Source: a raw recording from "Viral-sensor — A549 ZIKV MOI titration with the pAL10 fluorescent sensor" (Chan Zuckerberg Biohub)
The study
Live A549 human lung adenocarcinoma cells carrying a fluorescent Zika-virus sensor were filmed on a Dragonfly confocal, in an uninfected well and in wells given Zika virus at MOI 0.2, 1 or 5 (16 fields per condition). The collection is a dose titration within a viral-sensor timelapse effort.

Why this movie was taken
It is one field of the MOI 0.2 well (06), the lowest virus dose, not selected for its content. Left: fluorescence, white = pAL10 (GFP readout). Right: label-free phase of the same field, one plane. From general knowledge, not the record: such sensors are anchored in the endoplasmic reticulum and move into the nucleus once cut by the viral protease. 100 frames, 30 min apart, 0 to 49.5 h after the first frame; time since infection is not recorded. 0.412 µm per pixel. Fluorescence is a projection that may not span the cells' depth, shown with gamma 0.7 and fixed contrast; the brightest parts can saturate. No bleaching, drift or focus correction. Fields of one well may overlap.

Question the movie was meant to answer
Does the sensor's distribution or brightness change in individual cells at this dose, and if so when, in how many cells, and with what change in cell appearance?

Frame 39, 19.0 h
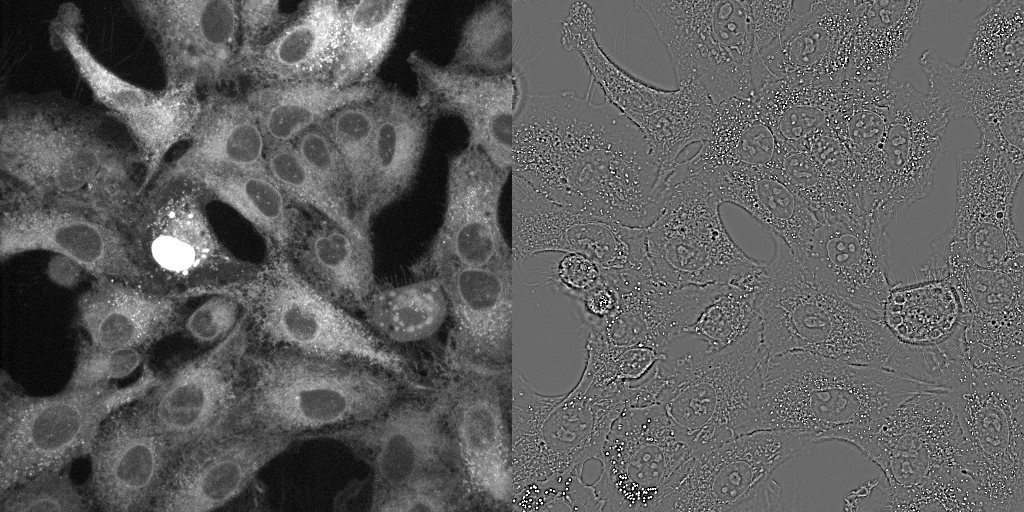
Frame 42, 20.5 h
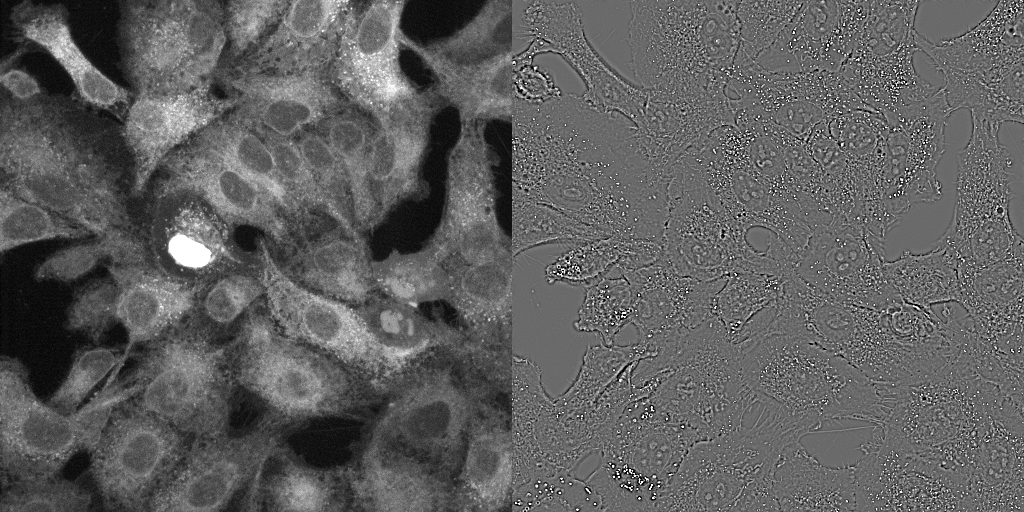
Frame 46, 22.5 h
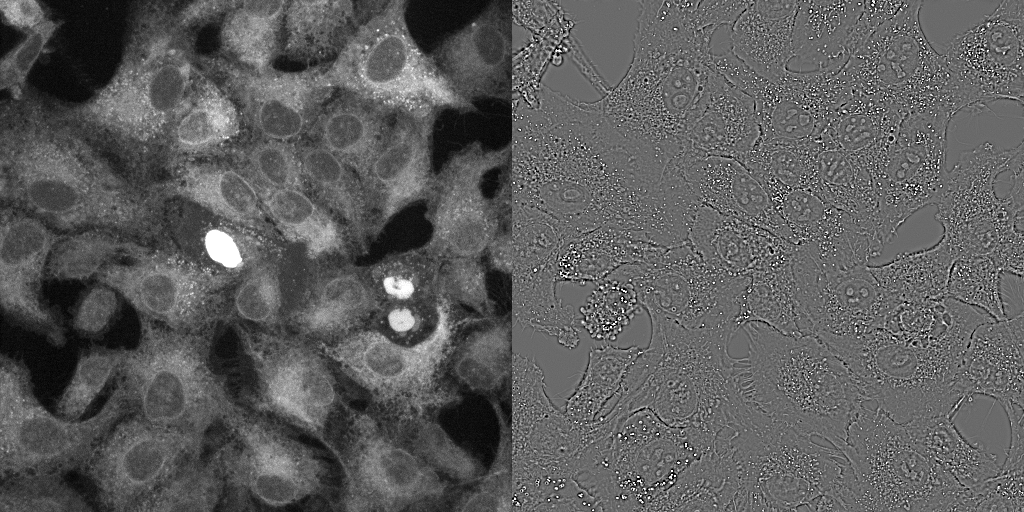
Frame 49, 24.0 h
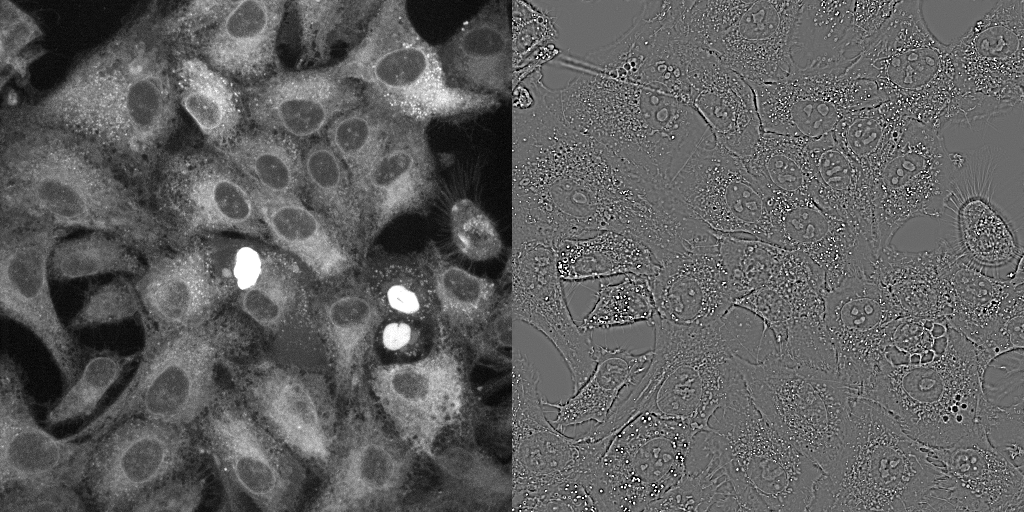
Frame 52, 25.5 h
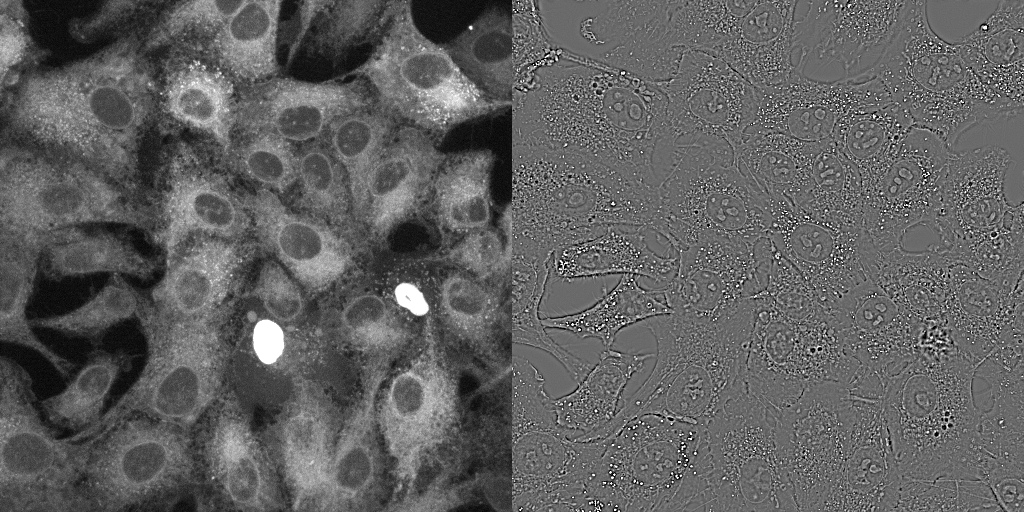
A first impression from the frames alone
Two of the four late converts were contact neighbours of the living first convert about 10 h before they converted. Seen: tracking nuclei backwards through the close-ups, the elongated convert (pale at 34.5 to 35 h) is the cell just above the first convert's nucleus at 22.5 to 24 h. The third convert (pale at 32 to 32.5 h) is the next cell along at those times. The first then migrates away toward the left opening, so its origin is hidden at the moment it converts. This changes the notes' reading, which stressed closeness to the dead lineage's remains and treated the elongated convert as separate. Inference: virus may have passed from a living, intact, GFP-bright cell, with a delay of about 8 to 12 h between contact and visible cleavage. Against this, at least two other contact neighbours, the cell to the left and the small dim cell below, do not visibly convert, so contact alone is not enough. Slow primary infection also remains possible.

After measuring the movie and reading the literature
Two late Zika-sensor cells are sisters
Two cells that switched on a Zika sensor late had been neighbours of the first switched-on cell, but they are sisters from one division, and two equally close neighbours never switched, so this one field cannot show that the virus passed by contact.

The test that would settle this, contact against later conversion across all 16 fields, could not be run: of five other movies opened, none has enough tracked converts, and the automatic contact mask failed. What follows is one field.

The first reader's tracking is right. Reading frames backwards and tracking forwards from frame 47 both lead to E, the elongated convert, and T, the first of the side-by-side pair. At frame 47 their nuclei are 24.5 and 32.8 µm from that of C1, the first convert. By eye both adjoin C1's pale cytoplasm by about frames 47-50. Contact is judged in a projection, so cells overlapping at different depths could look as if they touch; tracks, onset times and the division do not depend on that. F, the second of the pair, looks like a neighbour too, so 3 of 4 late converts were.

The meaning changes with lineage. T and E are sisters: one island cell is in metaphase at frame 21 (10 h), and its daughters lead to T and E in fluorescence and phase. F comes from the adjacent island cell; F's sister h is unconverted through frame 90. Two of the converts are therefore one pair sharing position and perhaps susceptibility, not two independent events.

Contact is not sufficient. S and L, the two cells nearest C1 on average, stay unconverted through frame 90. Among 11 cells with a usable fate, 3 of 5 apparent neighbours and 1 of 6 others convert (p about 0.20; 0.33 counting sisters once). Rank tests look stronger (p 0.006 for T, E, F and C1; 0.07 with the fifth convert), but closeness to the dying lineage D does as well for all four (0.0065), though not for E and T alone (0.20). All are post hoc.

Timing cuts both ways. A published Zika sensor in A549 first translocates 8-9.5 h after infection (PMC5850402). E's 12-14 h from apparent contact fits; T's 7-9 h is at or below that minimum, so T was probably infected earlier. Inheritance through the 10 h division would need 21-25 h, which is long but not excluded. In field 003001 one cell converts at about 42 h more than 100 µm from any earlier convert in view, so a visible infected neighbour is not required. The uninfected field shows no conversion in frames viewed.

Best reading: a local second round with source and route unresolved, about 60%, of which contact from living C1 is about 12%; slow primary infection about 25%; inheritance about 10%. Local second-round spread is known for rotavirus (abstract only). What is left is a caution from one sister pair: correct neighbour counts for lineage before inferring transmission.

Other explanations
1. Slow or late primary infection, about 25%. For: one cell in field 003001 converts at about 42 h far from any visible earlier convert; T, E and F come from one four-cell island with a shared original exposure. Against: three conversions within about 4 h in one patch, long after the first pair.
2. Infection inherited by T and E from their mother, about 10%. For: both sisters (2 of 2) convert, 3-4 h apart; the mother abutted D from about frame 4 until dividing. Against: onset follows division by 21-25 h, long against 8-9.5 h; 1 of 2 F/h sisters did not convert through frame 90.
3. Release from dying D rather than living C1 (inside the 60%). For: F touches D's daughters at frames 44-50, and n is about 33 µm from D. Against: E averaged 85 µm from D, and q, which also touches D, is not seen to convert while its track is usable (to about frame 59).
4. Coincidence of position, or other, about 5%. C1 sits mid-field and moved about 40 µm in a few frames (frames 47-53), so many cells become neighbours.
5. Tracking error for E, T or F: very unlikely, since backward and forward tracks agree.

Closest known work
Nearest opened: PMC5850402 (passages), a ZIKV protease-cleaved NLS-GFP reporter in A549, filmed live; first translocation 8-9.5 h after infection. Same virus, cell type and sensor principle; the passages read do not score neighbour spread or lineage. What is left as new here is only the sister relation of two late converts, n = 1 pair.
PMC9640912 (passages): ER-anchored dengue reporter in U2OS, translocation from about 8 h, half-maximum about 14 h; no neighbour analysis in the passages read.
PMC11854656 (abstract only): rotavirus second round confined to the area around the first infected cell, and faster than the first; different virus, and there the first cell dies.
PMC5094736 (abstract only): HIV cell-to-cell spread gives earlier gene expression; different virus.
PMC6039982 (abstract only): A549 pedigrees show correlations after a toxin; bears on sister non-independence.

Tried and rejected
Automatic mask of C1's pale cytoplasm: picked fragments or nothing. First C1 tracker lost the nucleus after frame 50; redone in a check. Automatic convert counting across fields: false hits in the control, missed cells. Several background tracks drift after about frame 60, so fates are claimed only for L, S, c, d, e, f, h; r borders C1's sheet but its fate is not claimed. The fifth convert being cell n is probable from spaced frames, not proven. MOI 1 field not opened (five-movie limit).

